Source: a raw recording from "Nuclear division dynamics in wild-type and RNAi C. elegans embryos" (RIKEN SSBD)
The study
A collection of 3D time-lapse recordings of early C. elegans embryos, either wild type or with one gene silenced by RNAi, made to measure nuclear division dynamics. No paper accompanies the record used here.

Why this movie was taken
It is one of the wild-type (N2) recordings in the collection, with no gene silenced. It was not chosen for any particular event and may be uneventful. Imaging is label-free DIC, so there is no fluorescent marker and grey levels show optical relief, not a molecule. The six panels, in reading order, are six focal planes of the same embryo, 3.5 µm apart; they are not six embryos or six times. A nucleus can pass from one panel to the next, or appear in more than one. There are 180 frames, 40 s apart, from 0 to 119.3 min; time since fertilisation is not recorded. Scale 0.158 µm per pixel. Anterior is not marked. Each frame was shrunk and divided by its median brightness, so overall brightness changes over time cannot be read. Twenty-three frames are missing from this copy and are black; these are not biological events. Material between or outside the planes may be missed.

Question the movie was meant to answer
When and where do nuclei divide in an unperturbed early embryo, and how do their number, position, size and timing change during the recording?

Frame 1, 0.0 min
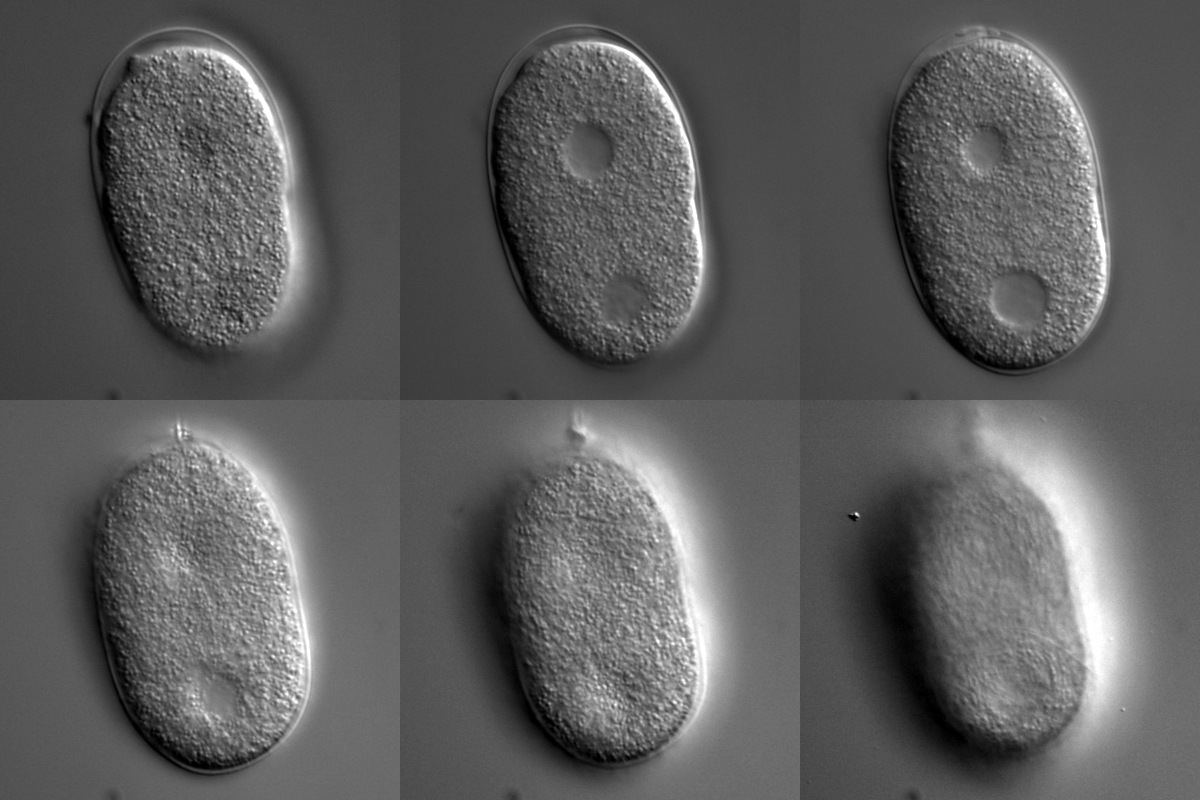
The system is an early *C. elegans* embryo inside its eggshell, a large cell packed with yolk granules and other organelles. Nuclei exclude these granules, so in DIC they appear as smooth discs. In this species, fertilisation leaves two pronuclei: the oocyte's, normally anterior, and the sperm's, near the future posterior pole. From other work, sperm centrosomes nucleate microtubules along which dynein draws the pronuclei together, while actomyosin flow and PAR proteins polarise the cortex. The first spindle then divides the zygote unequally into AB and P1, which go on to divide at different times. This recording follows that division timing and geometry without any gene silenced.

The embryo is most likely a one-cell zygote in the pronuclear stage. Two separate, rounded nuclei, each about 8 µm across, lie some 24 µm apart, yet no membrane crosses the cytoplasm between them in any plane, which argues against a two-cell embryo. One lies about a third of the way from one end and the other near the opposite pole, so the latter is probably the sperm pronucleus and its pole the posterior; their movement should test this. Shallow indentations of the cell surface suggest cortical contraction, perhaps early pseudocleavage. Both envelopes look intact, so mitosis has not visibly begun.

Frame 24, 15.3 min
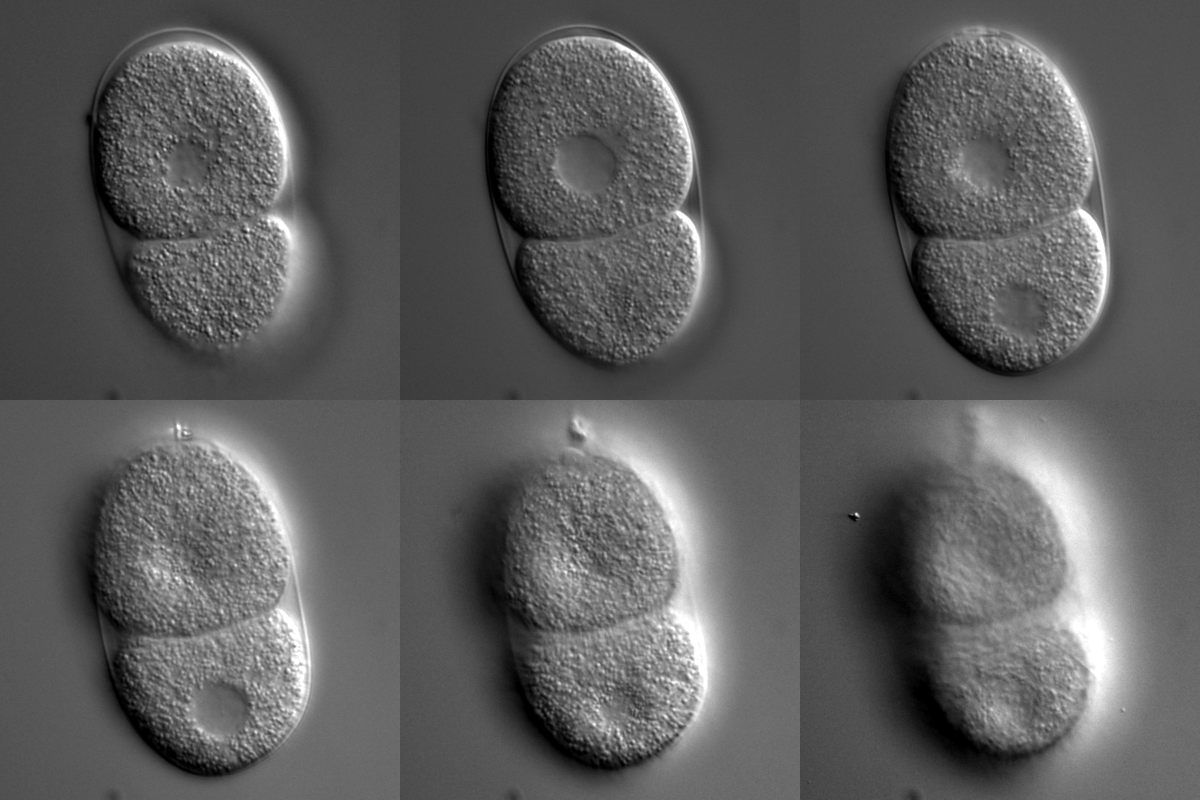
The zygote completes its first mitosis and divides unequally, confirming the one-cell reading. The pronuclei close their wide gap quickly: by 0.7 min they touch, slightly posterior of the middle, and by 2.7 min the joined pair has centred, as the shallow surface indentations relax at the end of pseudocleavage. That speed fits transport along sperm-aster microtubules. By 4.7 min their round outlines are gone, leaving an irregular granule-poor region that lengthens along the embryo, so the envelopes have probably broken down and a spindle has formed. Furrows indent both sides by 7.3 min and cut deeply by 8.0 min, and small daughter nuclei appear on either side of the new boundary by 10.0 min. They swell as they import protein and decondense chromatin, reaching roughly 9.5 µm in the larger cell and 8.5 to 9 µm in the smaller.

The smaller daughter inherits the pole where the presumed sperm pronucleus lay, so it is P1 and the larger is AB. In other work, PAR-dependent cortical pulling displaces the spindle posteriorly, producing this asymmetry. AB's nucleus has moved to its cell centre, while P1's lies toward the posterior; both are in interphase or early prophase.

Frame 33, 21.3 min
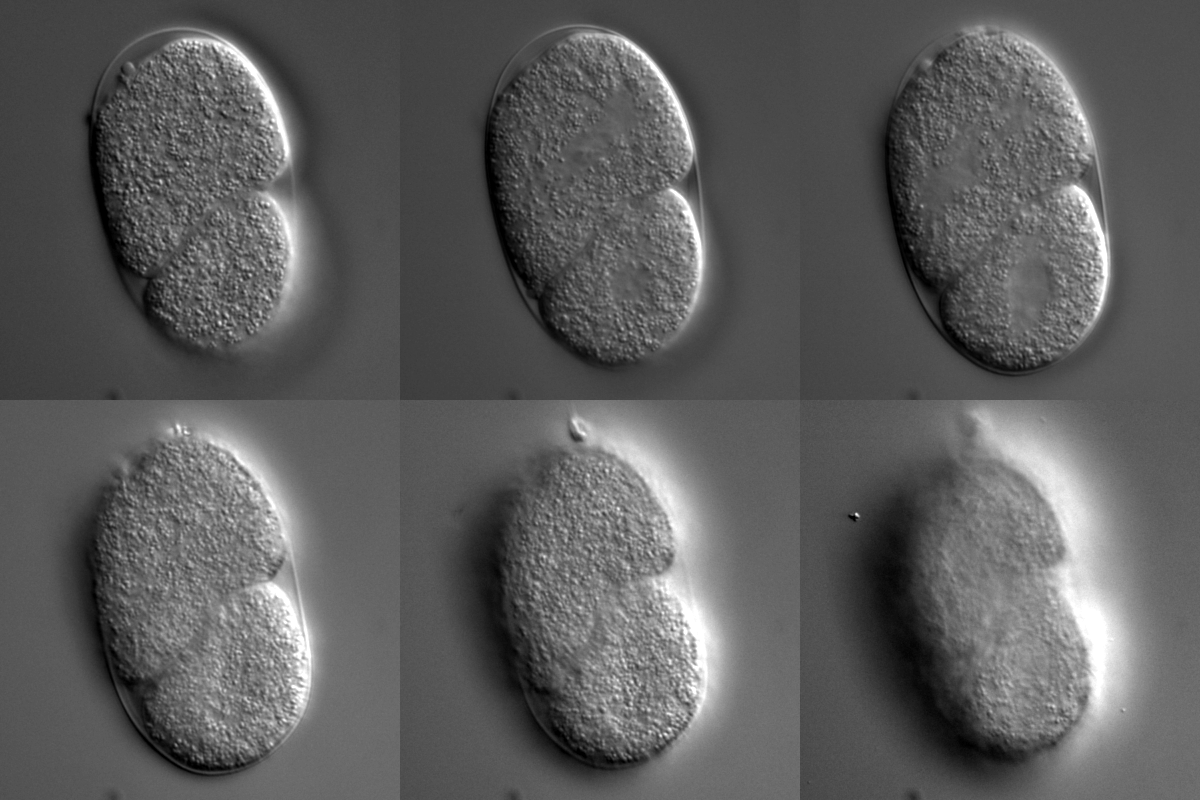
AB has entered mitosis first and is probably in anaphase, while P1 follows a few minutes behind. AB's nucleus swells slightly until 17.3 min, then loses its crisp outline around 18.7 to 19.3 min as its envelope breaks down. By 21.3 min two separate granule-poor areas, probably the spindle-pole regions, lie obliquely across AB at slightly different depths, but no completed cleavage separates them.

AB has also lengthened, and its contact with P1 has swung from nearly transverse to strongly oblique since 20.0 min. AB's spindle usually starts transverse and is skewed as it elongates within the tight eggshell; the same process probably acts here. The side where AB extends posteriorly would then become dorsal, where ABp forms.

P1's nucleus moves toward its cell centre and stays distinct through 20.0 min, then becomes an elongated, poorly bounded clearing along P1's long axis, suggesting recent envelope breakdown and spindle assembly. In other work, P1's lag reflects PAR-dependent differences in cell-cycle regulators and checkpoint activity.

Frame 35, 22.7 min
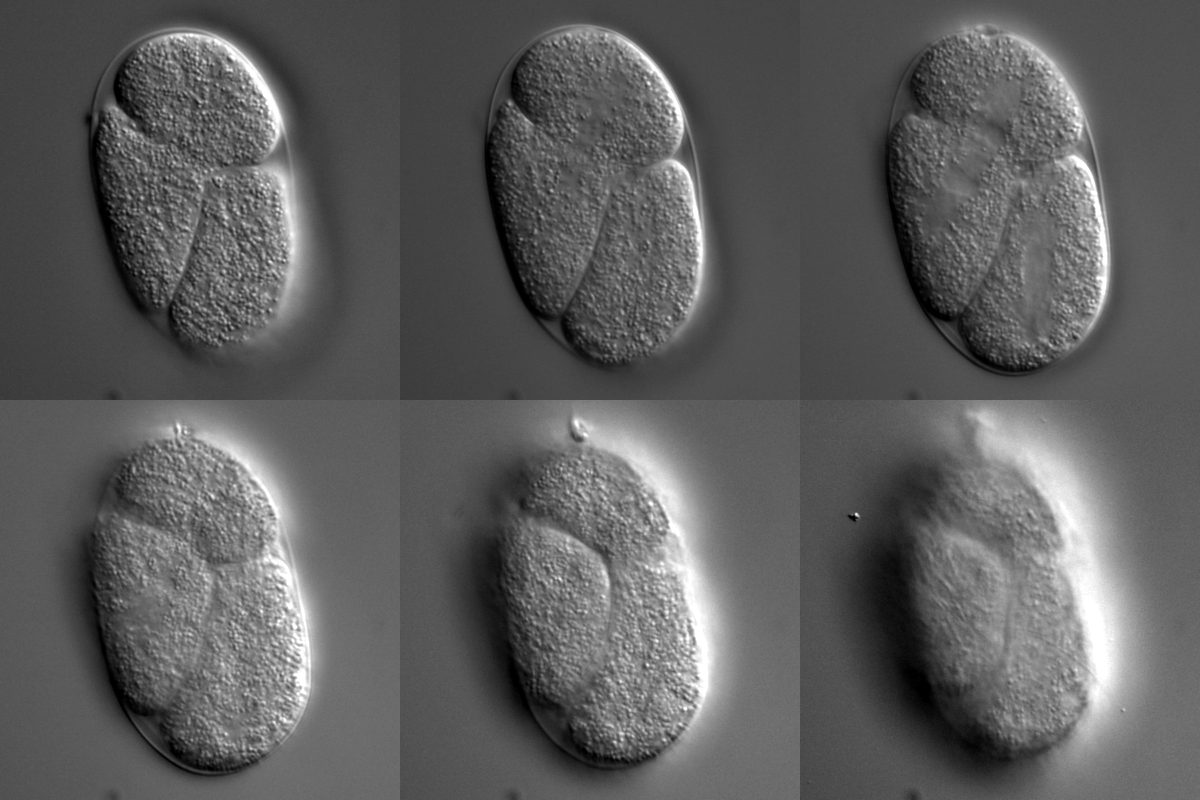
AB is undergoing cytokinesis, producing an anterior ABa and a more posterior ABp, which supports the earlier anaphase reading. A shallow surface notch at 22.0 min has become a deep furrow by 22.7 min. The daughters look separated in the outer planes, but the boundary is unclear in the middle planes, so ingression is probably unfinished there. In other work, RhoA-driven actomyosin rings cut between the segregated chromosomes. Granule-poor areas flank the division plane, but neither daughter yet shows a crisp, rounded nucleus.

ABp has slid posteriorly along the presumed dorsal side, while P1 has stretched anteriorly along the opposite side, turning their contact nearly parallel to the long axis. Spindle elongation and eggshell confinement probably drive this skew together. P1's anterior end now lies beside both AB daughters.

P1's clearing has lengthened and narrowed along its cell axis, consistent with a metaphase or early-anaphase spindle. P1 has no furrow yet, so its lag persists.

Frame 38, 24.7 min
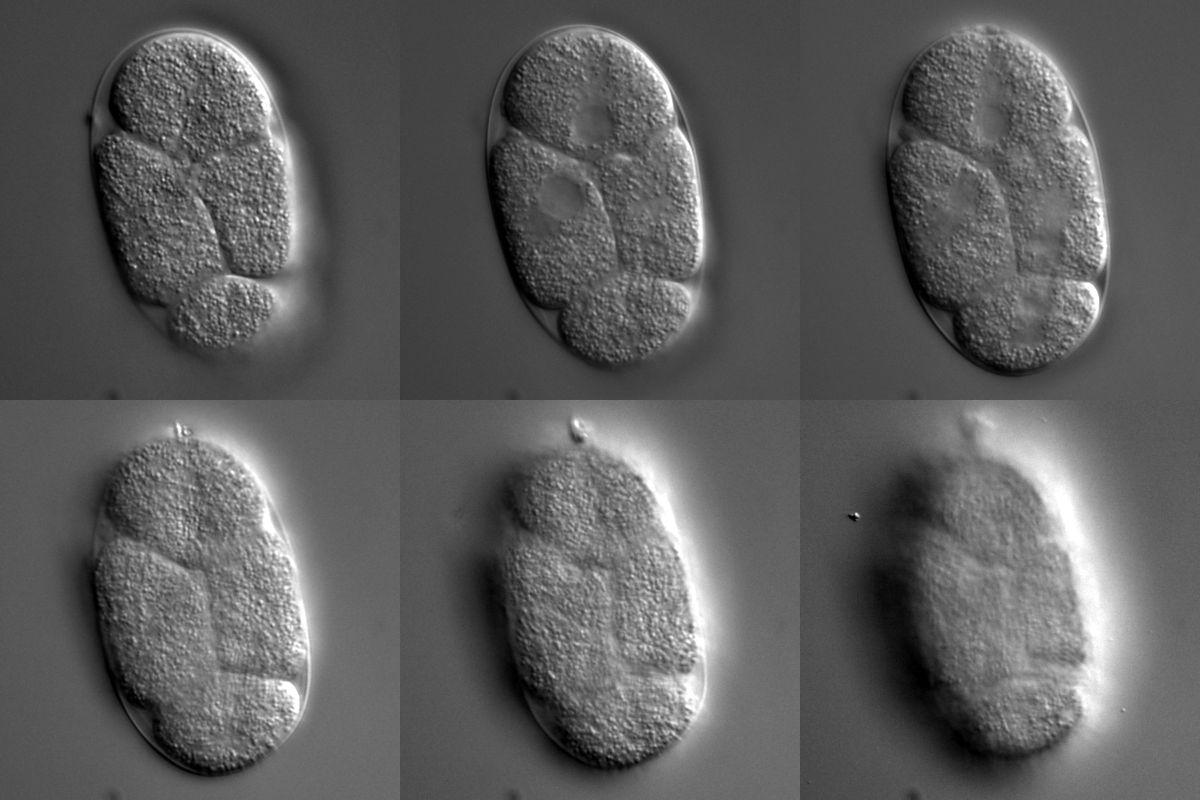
P1 is now in cytokinesis, producing a larger, ventral EMS and a smaller, posterior P2. Between 24.0 and 24.7 min a furrow cuts in from the presumed ventral surface. It crosses P1 in the shallowest plane, but the middle planes do not show clear closure. Granule-poor regions remain on both sides, without crisp nuclei, consistent with late anaphase or telophase. P1 thus furrows roughly 2 to 3 min after AB. The posterior position of the cut probably reflects renewed PAR-dependent spindle displacement.

ABa and ABp have rebuilt their nuclei: small smooth areas at 23.3 min become rounded discs by 24.7 min, roughly 5 to 6 µm across, as nuclear import and chromatin decondensation presumably resume.

The cells are settling into the rhomboid four-cell arrangement. P2 already touches ABp but not ABa in these planes. In other work, P2 signals through APX-1/Notch to ABp and through Wnt to EMS, so this geometry helps specify their fates.

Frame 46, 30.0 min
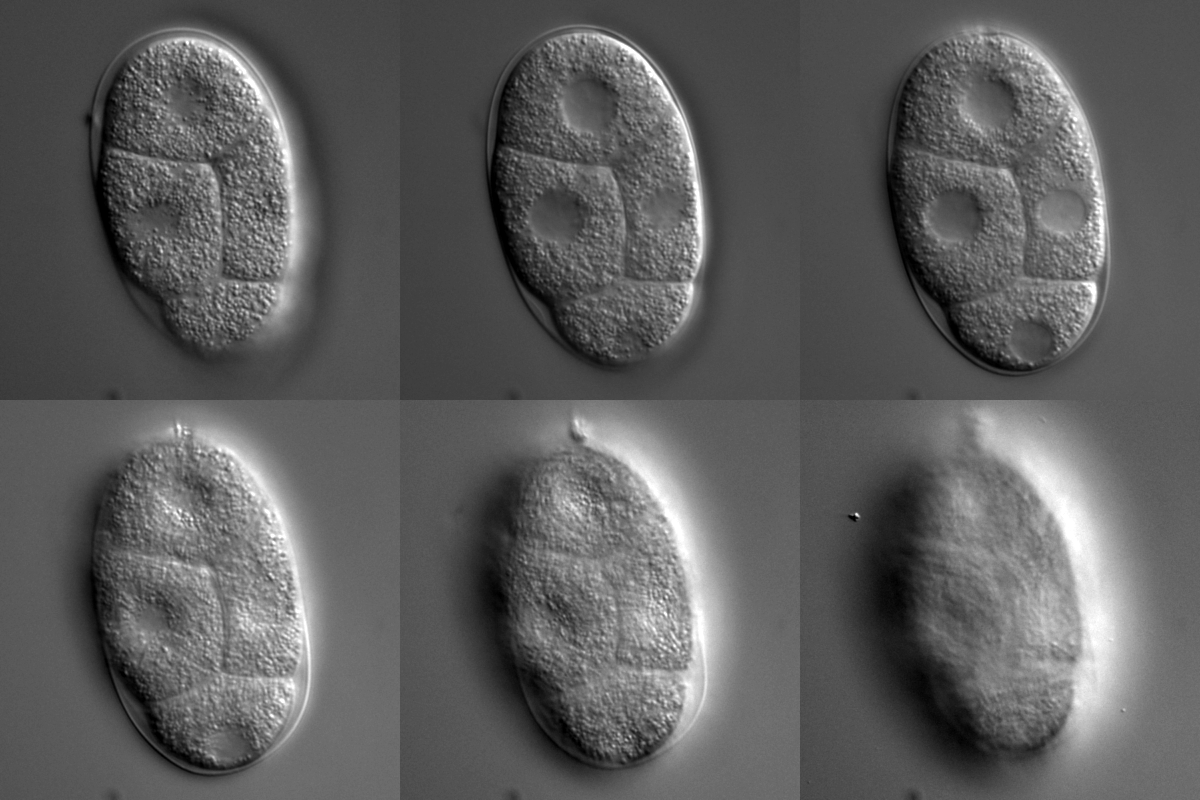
P1 appears to have finished dividing, and all four cells (ABa, ABp, EMS and P2) are now in interphase or early prophase, since each has one smooth, intact nucleus. The EMS–P2 boundary is distinct in most planes. Their nuclei reform about two minutes after the AB daughters', appearing as small clearings around 25.3 to 26.7 min, then swell to roughly 7 µm in EMS and 6 µm in P2. ABa and ABp have reached about 7.5 to 8.5 µm, scaling with their larger cells and earlier start.

The EMS and P2 nuclei begin near the new boundary and drift apart, EMS's anteriorly toward its cell centre and P2's toward the posterior; centrosome-anchored microtubules and dynein probably drive this.

The cells also press together, as the surface notch between ABa and EMS fills in and the contacts straighten, probably because cortical tension falls after mitosis while adhesion persists. P2 still touches ABp and EMS but not ABa, preserving the signalling geometry.

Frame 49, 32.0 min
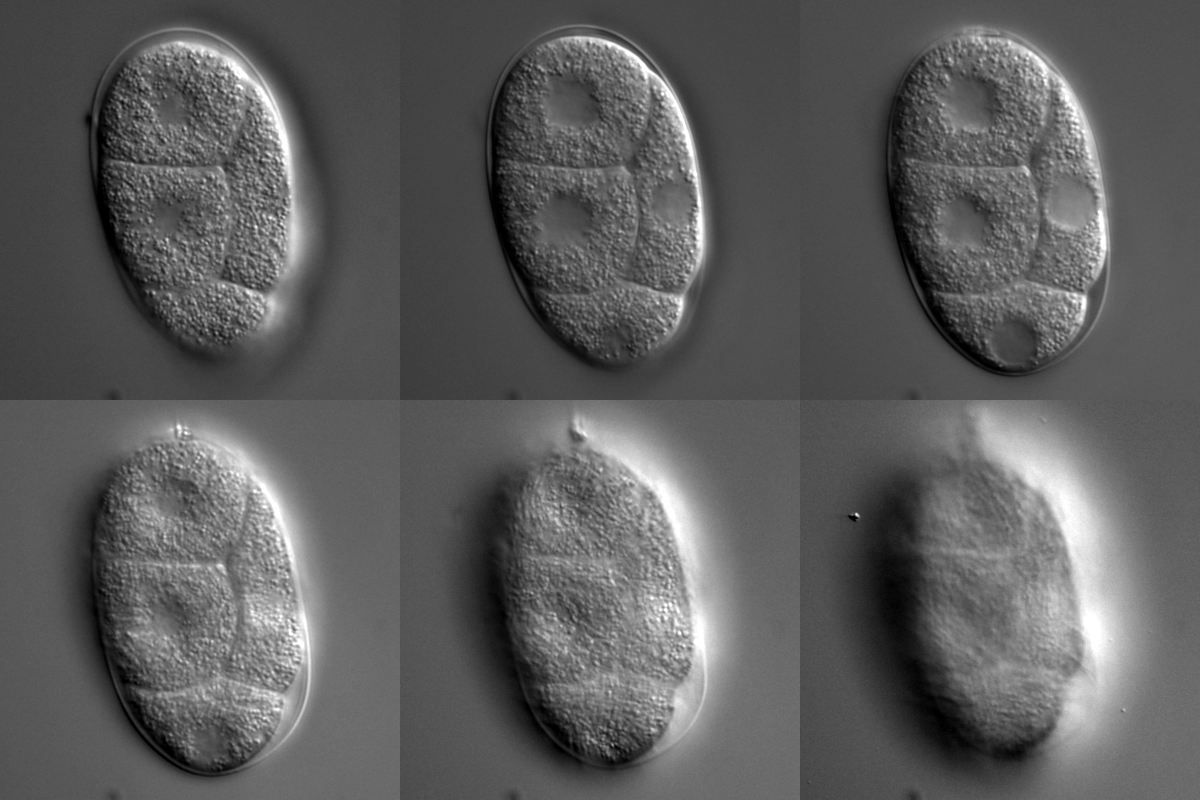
The four cells rearrange before their next divisions, with nobody yet in clear mitosis. The ABa–EMS contact, indistinct in the middle planes at 30.0 min, becomes a clear boundary running obliquely forward to the ventral surface by 31.3 to 32.0 min. EMS narrows in these planes as ABa and ABp widen toward it. The notch between ABp and P2 fills dorsally, while one opens between EMS and P2 ventrally.

EMS's nucleus also becomes clearer in a shallower plane, and its boundaries fade from the deep ones. Together this suggests the cell group is beginning to roll slightly about its long axis inside the eggshell, though local changes in cortical tension and adhesion could contribute. Contact topology is preserved: P2 still touches ABp and EMS, but not ABa.

All four nuclei remain granule-free. Those of the sisters ABa and ABp have somewhat more irregular margins than those of EMS and P2, possibly reflecting prophase and centrosomal microtubules pressing on the envelope, but envelope breakdown is not evident.

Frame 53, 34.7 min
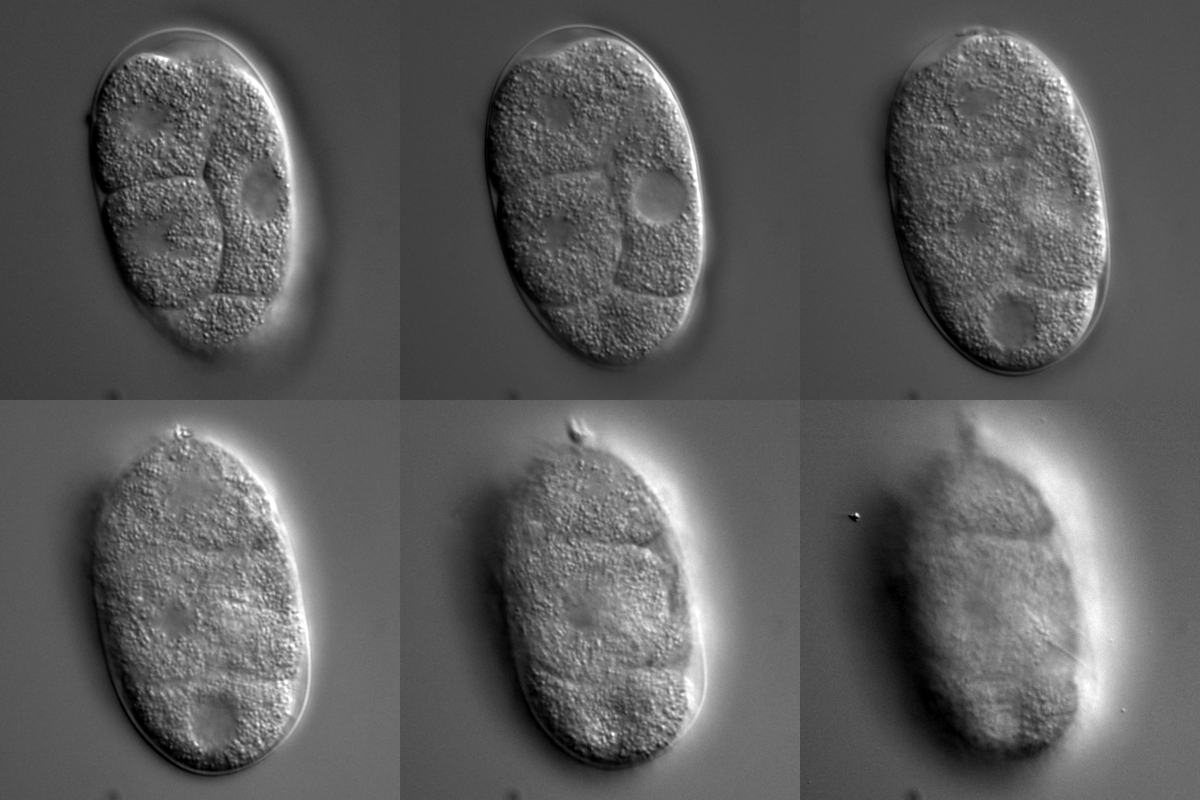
ABa and ABp have entered mitosis together, while EMS and P2 stay in interphase. The two AB sisters lose their nuclear outlines in step between about 32 and 34 min, some 14 min after their mother. EMS, along the ventral flank, keeps a crisp, swelling nucleus, now about 7 µm, and P2's nucleus is also intact.

By 34.7 min, faint granule-poor areas run through several depths of both AB cells. Their spindles probably lie obliquely through the thin, left–right dimension and are beginning anaphase, though no furrow is resolved.

The cell group begins to roll by 34.0 min and turns abruptly by 34.7 min: EMS's nucleus rises into the shallowest planes while ABp spans the embryo's width in the deepest. Spindles elongating within the confined eggshell could drive such rotation about the long axis. In compressed two-cell embryos, inward force from AB's constricting cytokinetic ring also turns the whole embryo inside its shell [PMC11194556], and a similar force could act here.

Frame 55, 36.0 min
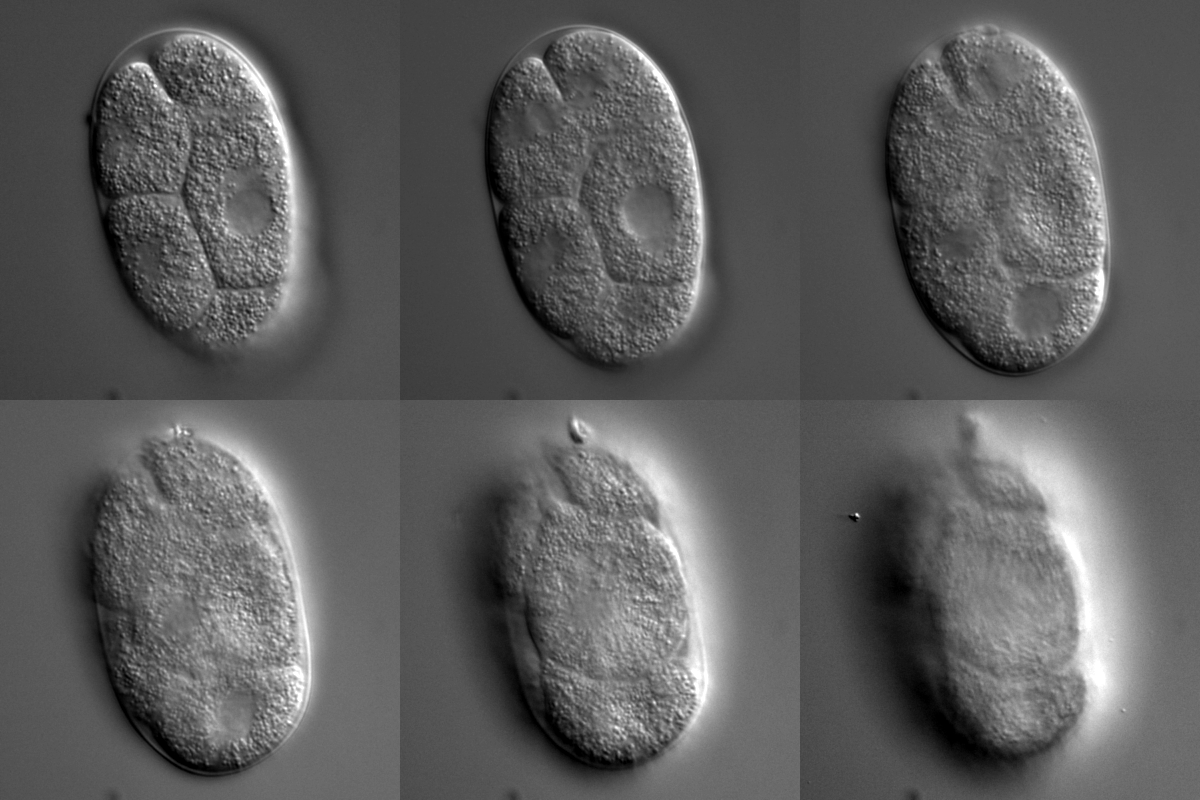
ABa is now in cytokinesis and ABp is probably following in step. A shallow notch at ABa's anterior surface cuts clearly inward by 35.3 min and becomes a deep cleft by 36.0 min, visible through most depths. Small granule-poor areas lie on either side of it, presumably where the daughter nuclei, ABal and ABar, are reforming. Closure is not resolved in the middle planes. The side-by-side daughters show that ABa's division axis now lies largely within the image plane.

ABp's spindle still seems to run through depth: one part rounds up in the deepest planes while another stays in the shallow flank, although no furrow between them is resolved.

EMS broadens in the shallow planes and its nucleus shifts inward from the flank, as shallow and deep cells keep sliding in opposite directions. Rolling therefore continues; AB elongation or ring constriction could supply the force. The EMS nucleus, about 7.5 to 8 µm, and P2's remain intact, preserving AB's lead. One ABa daughter sits farther anterior, which fits the known left–right spindle skew, but handedness is unproven here.

